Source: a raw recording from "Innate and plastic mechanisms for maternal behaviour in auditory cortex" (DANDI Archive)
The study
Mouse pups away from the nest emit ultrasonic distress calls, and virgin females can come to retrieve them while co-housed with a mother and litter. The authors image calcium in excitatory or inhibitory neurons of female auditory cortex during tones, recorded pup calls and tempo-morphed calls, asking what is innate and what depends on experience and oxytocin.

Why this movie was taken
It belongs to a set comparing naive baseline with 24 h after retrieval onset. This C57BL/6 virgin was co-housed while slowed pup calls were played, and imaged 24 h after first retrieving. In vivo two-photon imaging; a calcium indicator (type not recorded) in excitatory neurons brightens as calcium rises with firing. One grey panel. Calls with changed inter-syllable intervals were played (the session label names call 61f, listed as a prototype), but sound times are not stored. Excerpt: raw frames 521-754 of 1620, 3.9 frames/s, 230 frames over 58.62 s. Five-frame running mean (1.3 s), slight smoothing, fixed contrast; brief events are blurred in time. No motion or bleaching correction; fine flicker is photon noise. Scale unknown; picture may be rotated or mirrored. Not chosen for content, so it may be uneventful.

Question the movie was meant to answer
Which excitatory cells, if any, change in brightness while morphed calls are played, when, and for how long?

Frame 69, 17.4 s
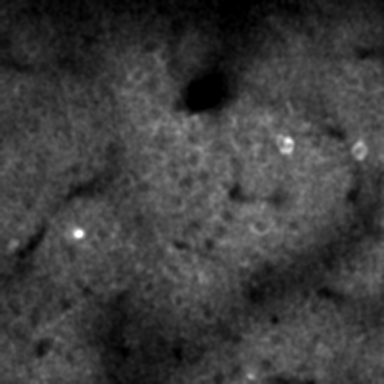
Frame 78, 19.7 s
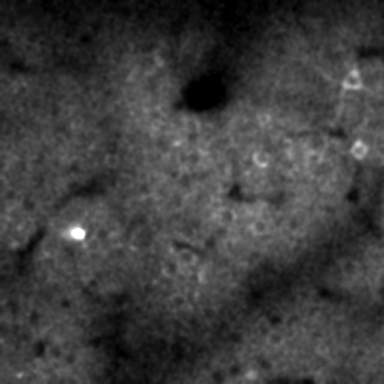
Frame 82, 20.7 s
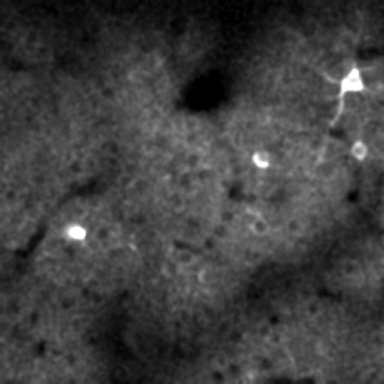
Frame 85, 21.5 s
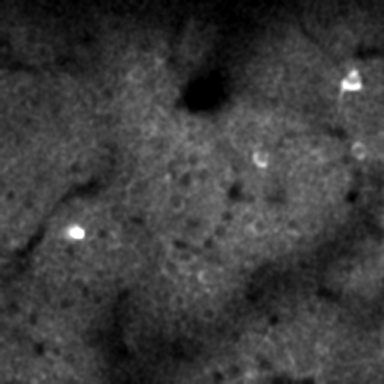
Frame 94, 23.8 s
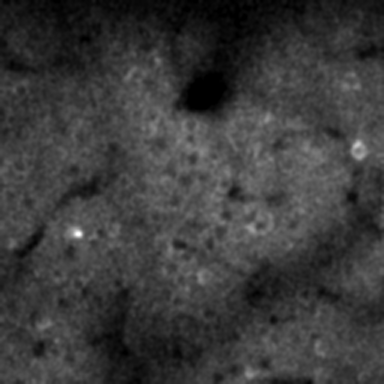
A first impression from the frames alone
From about 17 s, activity peaks in different cells fall on a common beat of roughly 3 to 3.5 s, which may be hidden stimulus timing. From the frames and notes, the edge ring cell peaks near 17.4, 20.5, 24.1 and 27.1 s. The small neuron below the large vessel then peaks near 30.7 and 34 s, and the fork near 37 s. Successive gaps are about 3.1, 3.6, 3.0, 3.6, 3.3 and 3 s. The beat continues although the responding cell changes, and the notes treat the late bursts as unrelated solitary events. Inference: a repeated sound, or a slow network rhythm, could set the times while different cells answer. Cautions: the pattern was found after looking, there are few events, and the burst at 41.5 s and the activity near 2.8 and 9 s fit the beat poorly.

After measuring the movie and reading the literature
Supposed three-second beat is mostly cell choice
The flashes the reader timed are real, but when the cells that suggested the pattern are left out, the other active cells fit the three-second beat no better than chance, so no shared rhythm is shown.

The tests that would settle this, comparison with sound times and analysis of all 1,620 raw frames, could not be run: neither is available, and the source paper could not be opened. What follows concerns one 58.6 s clip and five other movies.

The claim is that from about 17 s different neurons take turns on a shared beat of 3 to 3.5 s, perhaps set by unseen playback. The flashes are genuine. The ring cell at the right edge brightens at 17.4, 20.5, 24.1 and 27.1 s, a small neuron at 30.7 and 33.8 s, and a forked process at 37.1 s, all well above noise. They have cell or dendrite shapes, and the field is steady.

The shared beat is not shown. If the cells that suggested it are left out, 18 of 53 remaining peaks lie within half a second of a beat, 34%, which is what coverage alone gives. Across 69 sites there is no autocorrelation at the claimed period and no phase locking once bursts are kept intact (p 0.50). The method finds an injected beat in 75% of runs when a fifth of events follow it, but would usually miss one followed by a tenth.

Some measurements lean the other way. Of the 18 strongest peaks in all cells, 11 are on the beat and 3 midway (p 0.088), though 6 of the 11 belong to the reader's own cells. A looser shuffle, which ignores ordinary synchrony, gave p 0.012. The same mouse's naive baseline gave an uncorrected hint (p 0.032). None survives a stricter null or allowance for six movies.

The ring cell's four even peaks remain: 1 of 35 sites here and 0 of 400 elsewhere. Random cells processed the same way produce such a run in 0 to 0.7% of cases, so one in 435 is unremarkable. The running mean itself does not favour gaps of this length. Choosing this excerpt and these cells is the likelier source of the pattern.

If playback left a mark, a period near 10 s is clearer, but only in one other mouse; here it is weak and absent for large events.

The nearest paper opened, PMC6737089, already describes irregular ensembles of variable membership in mouse auditory cortex. What was seen is irregular activity; its cause, sound or otherwise, is untested. Likelihood of selection as the explanation: about 85%.

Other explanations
1. Playback every 3-3.5 s driving changing cells. For: calls were being played; the measurements listed under 'against' above. Against: no pooled period here. A longer interval has some support: pooled autocorrelation near 10 s in NV39 is 0.46 (p<0.001), but here it is 0.26 (p 0.027, all events) and 0.07 (p 0.35, large events), and it is not significant in the other four. Raw lengths 1220, 1620, 2020 equal 20 plus multiples of 40 frames (10.24 s), but 1659 does not; inference only. Cause untested. About 5%.
2. Slow network rhythm at that period. Against: negative whole-image autocorrelation. About 3%.
3. The ring cell alone was bursting regularly. For: 0.006 such cells expected here from resampled gaps, 1 seen. Against: random (Poisson) cells passed through the same 5-frame mean give such a run in 0 to 0.7% of cells depending on rate, so 1 in the 435 sites of six movies is unremarkable. About 15%; overlaps the best explanation.
4. Imaging or averaging artefact. The transients are cell-shaped and far above noise, and the running mean does not favour 3-3.7 s gaps (5.2-10.1% of gaps with it, 6.5-10.3% without). About 1%.

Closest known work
Nearest: PMC6737089 (opened, passages). Two-photon imaging of mouse A1 excitatory cells: firing irregular (CV 1-2), ensembles of highly variable size, spontaneous and sound-driven. Same: irregular bursts with changing members. Differs: 30 Hz, tones, trials 10-15 s apart, no maternal experience. Nothing new is left once the beat is withdrawn.
PMC12866753 (opened, passages): layer 2/3 auditory cortex shows desynchronised activity mixed with population bursts; a sleep study with sounds every 2 s.
PMC8387235 (opened, passages): co-housed virgins and cortical responses to pup-call playback; the passages give no playback interval and no slow rhythm.
PMC13321355 (opened, passages): brain-wide responses to pup calls; no cortical beat in passages read.
PMC5603709 (opened, passages): electrodes in auditory cortex and basal forebrain; its slow rhythmic basal forebrain cells were tested at 2-8 Hz, not about 0.3 Hz.

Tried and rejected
First gap-permutation test (p_perm) discarded: it collapsed clusters to one time, inflating the null; replaced by block permutation. Per-cell circular shift gave phase p 0.012 here, and below 0.05 in two naive movies, but it destroys ordinary synchrony between cells. The 40-frame clock: folds of the mean image correlate across movies (mean r 0.23, p 0.0145), driven by three movies (r 0.64-0.82); this movie correlates 0.35, 0.33 or about zero with others; suggestive only. Merging sites of one cell hardly changes counts (69 to 68 units). The fork ROI of a check overlaps a neighbouring cell (x312,y143), so its 26.6 s peak is not used as evidence. Not possible: sound times, full unaveraged recording. Long chains are longer in movies with more events (up to 17), so chain length is not evidence by itself.

